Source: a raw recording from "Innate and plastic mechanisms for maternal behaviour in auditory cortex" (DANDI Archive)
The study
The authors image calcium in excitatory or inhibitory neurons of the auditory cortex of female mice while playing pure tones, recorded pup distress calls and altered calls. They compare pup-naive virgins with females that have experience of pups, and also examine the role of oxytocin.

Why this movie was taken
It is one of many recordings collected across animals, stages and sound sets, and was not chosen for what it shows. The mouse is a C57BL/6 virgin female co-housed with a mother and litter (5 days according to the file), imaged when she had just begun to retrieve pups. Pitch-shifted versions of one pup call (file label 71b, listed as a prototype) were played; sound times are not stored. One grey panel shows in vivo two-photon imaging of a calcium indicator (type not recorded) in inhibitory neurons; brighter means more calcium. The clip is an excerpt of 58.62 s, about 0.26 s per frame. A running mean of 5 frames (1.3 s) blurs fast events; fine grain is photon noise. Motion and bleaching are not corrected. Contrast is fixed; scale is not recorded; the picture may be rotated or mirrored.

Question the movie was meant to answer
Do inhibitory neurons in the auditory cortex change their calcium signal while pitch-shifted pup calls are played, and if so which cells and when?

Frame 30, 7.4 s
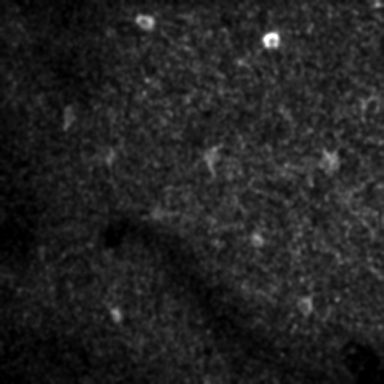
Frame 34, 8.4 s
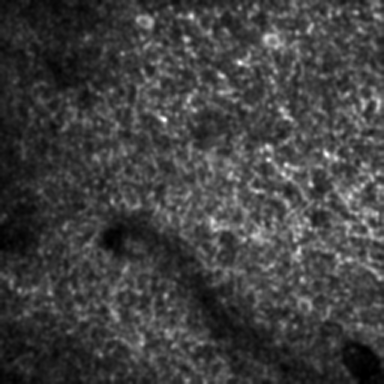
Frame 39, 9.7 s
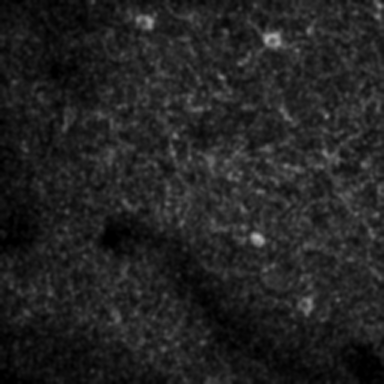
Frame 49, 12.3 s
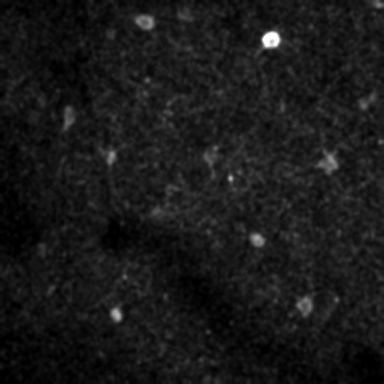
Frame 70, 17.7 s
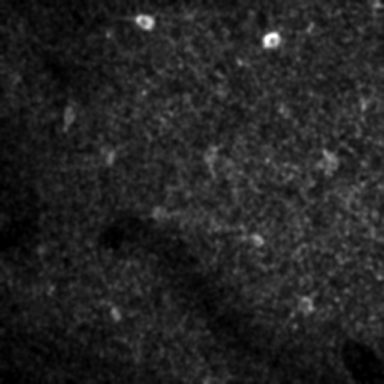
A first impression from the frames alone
Labelled neurites of inhibitory cells brighten together every 40 frames, far more uniformly than the somata. Frames: the mesh crests near 8.4, 18.7, 28.9, 39.2 and 49.4 s. Four crests reach 2.2-2.5 times rest and one only about 1.5. The cell bodies share the rise unequally, and several are hidden by the mesh rather than shut off. Established: calcium in neurites may come from local synaptic input or from processes of cells outside the plane. Inference: a timed input, most simply the calls, engages interneuron processes much more evenly than the dozen bodies in the plane. The sound times are missing, so call-evoked activity is not proven.

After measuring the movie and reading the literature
Sound-timed neurite mesh outshines nearby inhibitory cell bodies
In one recording from a mouse learning to care for pups, a fine web of fibres in the hearing cortex lit up in all five ten-second cycles, in nearly the same pattern in four, while the ten cell bodies measured responded less or less consistently.

What could not be tested comes first. Sound times, silent trials, depth, construct and a calcium-insensitive channel are all missing, so neither the sound link nor the identity of the fibres is proven.

What is seen is clear. Inhibitory neurons help decide which sounds a caring female treats as pup calls. Here their cell bodies are sparse, and the space between them is filled with labelled fibres. This mesh brightened in 5 of 5 cycles, 40 frames apart, to 2.3-2.6 times rest in four and 1.6 in one. All 200 soma-sized patches of mesh rose clearly at each strong crest; at the weak crest 83% did. All ten cell bodies rose less, in proportion, than nearly every patch at the strong crests, but only four of ten did at the weak one. Somata are brighter at rest, which lowers proportional rises; in absolute light 7-10 of ten still fall below the typical patch at the strong crests. Mesh is more uniform than somata in absolute change, but not in fractional change.

Four cycles show nearly the same filaments (r 0.73-0.78); the weak one differs (0.20-0.25), perhaps another pitch version, which rests on one event. The resting picture persists underneath, against a focus change.

Processing does not explain it. The 5-frame mean broadens each crest and lowers its peak but cannot make a 40-frame cycle; contrast is fixed, 0.02% of pixels saturate. The excerpt covers only 5 of about 24 trials, so the four-to-one split may not be typical.

The timing most simply reflects sound trials: file lengths equal 20+40n frames, and two other movies share the exact phase. Two more show it weakly and one, NV28, not at all. The strong repeating mesh itself was found in 0 of 5 other movies. It is therefore a one-field result.

One soma corrects the first reader's view that cells are merely hidden. The brightest loses raw light at all four strong crests (0.56-0.78) and hardly at the weak one. Added mesh light cannot do that. But it dips off cycle three more times, so suppression by sound is only suggestive.

The mesh most likely belongs mainly to inhibitory cells out of plane; axons, dendrites and leak into excitatory fibres remain open. Reliable somatostatin axon responses with inhibited layer-1 cells are known in auditory cortex (PMC6226614), and neuropil more reliable than somata in visual cortex (PMC5519560). The source paper was not readable. What remains new is the case. Aligning all trials to the stimulus log would decide whether mesh and dimming follow pitch.

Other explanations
Acquisition, laser or stage cycle: 3%; crest size and pattern vary and NV28 lacks it, but no calcium-insensitive channel exists to test it. Focus or movement shift as main cause: 3%; call-evoked arousal or movement as biological driver is not excluded. Local dendrites of the imaged cells: 15-20%. Leak of label into excitatory fibres: 15%; no construct in the record. Out-of-focus light as sole cause: low, since filaments repeat, though some haze is likely. Spontaneous fluctuation behind B's dips: 35%, because 3 of its 7 dips are off cycle.

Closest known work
Nearest: PMC6226614 (opened). In awake mouse auditory cortex, layer-1 somatostatin axons respond more to louder sounds and reliably to conditioned sounds; NDNF cells are inhibited at the axon peak, and this is lost when somatostatin output is silenced. Same: evoked inhibitory processes, possible inhibited soma. Differs: identified types, other sounds. PMC5519560 (opened): visual-cortex neuropil is stronger, more reliable than adjacent somata and coherent over at least 200 um. Same relation; differs in mixed label, analysis of putative excitatory cells, and area. Left as new: only the case, an inhibitory-labelled mesh during pup-call variants in a co-housed virgin, with one differing cycle. Also opened: PMC6544434 (sound suppression in visual cortex), PMC4460767 (VIP cells in A1), PMC7804939 (broad SOM inhibition in A1), PMC8387235 (photometry during co-housing); no such mesh in the passages read.

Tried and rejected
Focus shift, drift, saturation. 'Far more uniform' as a metric-free statement: holds in absolute, not fractional change. B's dip as firm sound-evoked suppression: 3 of 7 dips off cycle. General suppression: C, F and J look low after 0.7 ring subtraction but not consistently in raw light, so subtraction may create it. Suppressed somata in other movies: candidates only, within or near their null ranges.

